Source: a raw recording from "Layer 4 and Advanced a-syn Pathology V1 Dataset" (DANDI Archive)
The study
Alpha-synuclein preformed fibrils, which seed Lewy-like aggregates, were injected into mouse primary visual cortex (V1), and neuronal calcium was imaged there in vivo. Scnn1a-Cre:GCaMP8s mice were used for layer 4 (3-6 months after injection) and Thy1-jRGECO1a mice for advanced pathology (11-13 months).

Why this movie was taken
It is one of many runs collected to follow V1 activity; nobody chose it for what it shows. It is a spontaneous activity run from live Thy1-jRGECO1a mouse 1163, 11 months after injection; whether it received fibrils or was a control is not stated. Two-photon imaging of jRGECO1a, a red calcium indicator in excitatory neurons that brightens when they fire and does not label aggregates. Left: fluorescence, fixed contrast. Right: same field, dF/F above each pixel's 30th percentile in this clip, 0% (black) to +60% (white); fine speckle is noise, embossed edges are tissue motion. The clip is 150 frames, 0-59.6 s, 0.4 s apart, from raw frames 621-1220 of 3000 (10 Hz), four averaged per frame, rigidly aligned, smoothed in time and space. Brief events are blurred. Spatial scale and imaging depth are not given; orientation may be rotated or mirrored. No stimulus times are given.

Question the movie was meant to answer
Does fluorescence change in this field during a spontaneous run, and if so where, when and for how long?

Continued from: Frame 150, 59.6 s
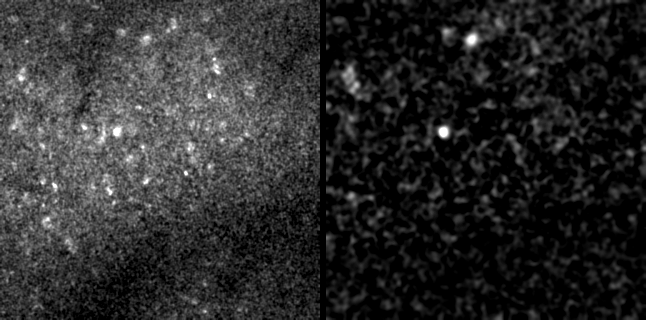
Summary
Thy1-jRGECO1a excitatory neurons brighten when spiking admits calcium and fade as it is cleared. Somatic firing stayed sparse, passing between single neurons and small groups. Three cells were raised at 0.0 s. A central row recurred: its outer two cells rose together at 3.6 and 8.0 s, all three weakly at 44.4 s, and all strongly from about 48.0 to 50.0 s. Scattered bursts filled the gaps, with a lull near 19.6 s and a joint recruitment at 22.0 s. An interior neuron stayed active at 26.0-30.4 s and fired again at 32.0 s, a soma beside the dim zone at 34.4-38.4 s, and an edge neuron at 50.0-53.6 s. That edge neuron and its neighbour fired together at 31, 40, 50-53, 57 and 59.6 s. The neuropil rose modestly across most or all of the field several times, most at 40.0 s. Shared, fluctuating drive probably recruited these groups; connections were not tested.

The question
Yes: fluorescence changes locally and repeatedly, with weaker field-wide changes beneath. Where is clear: compact, soma-sized signals in the interior and near the edges, with few in the dim zones. When is known to about 0.4 s, because averaging and smoothing blur events. Most signals last about 0.5-2 s; the longest strong ones last about four seconds. Diffuse rises of about 3-5%, near 0, 12, 13-14.5, 16, 40, 48.8 and 53 s, last roughly a second or two and reach 10% in places. Compact resting spots change sharpness by only about a tenth and the field shifts by less than a pixel, so focus drift explains little, though slight brain movement or blood-volume change could add to the diffuse signal. The clip covers only a fifth of the run, and unknown treatment prevents any conclusion about pathology.

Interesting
1. The three cells of the central row rise together more than chance: their pairwise correlations are 0.56-0.66 over the clip, against at most 0.37 for time-shifted copies, and about 0.5 before the 48 s event. They probably share local input. The row's middle cell also burst alongside a distant edge soma after 55 s, but that match does not exceed chance. Correlations across all 3000 frames, alongside pupil and running records, would check both.

2. Many very compact spots persist throughout without clear dF/F, and one row of them adjoins a soma that flares and fades. They could be lysosomal indicator, known for jRGECO1a in V1 (PMC4846379) and in Thy1-jRGECO1a mice (PMC6181368), or autofluorescent lipofuscin in an older mouse. I am fairly sure they are poorly responsive, but not of their identity. Spectral imaging, unlabelled littermates and LAMP1 or phospho-synuclein staining would separate these, and aggregates, from inactive neurons.

3. Three neurons kept strong signals for about four seconds each. The one beside the dim zone peaked twice, near 35.2 and 37.2 s, with two thin, probably dendritic processes, which favours repeated bursting over slow calcium clearance. I am fairly sure of the durations, but not of the cause. Faster imaging with targeted electrical recording, compared between fibril and control mice, would test it.

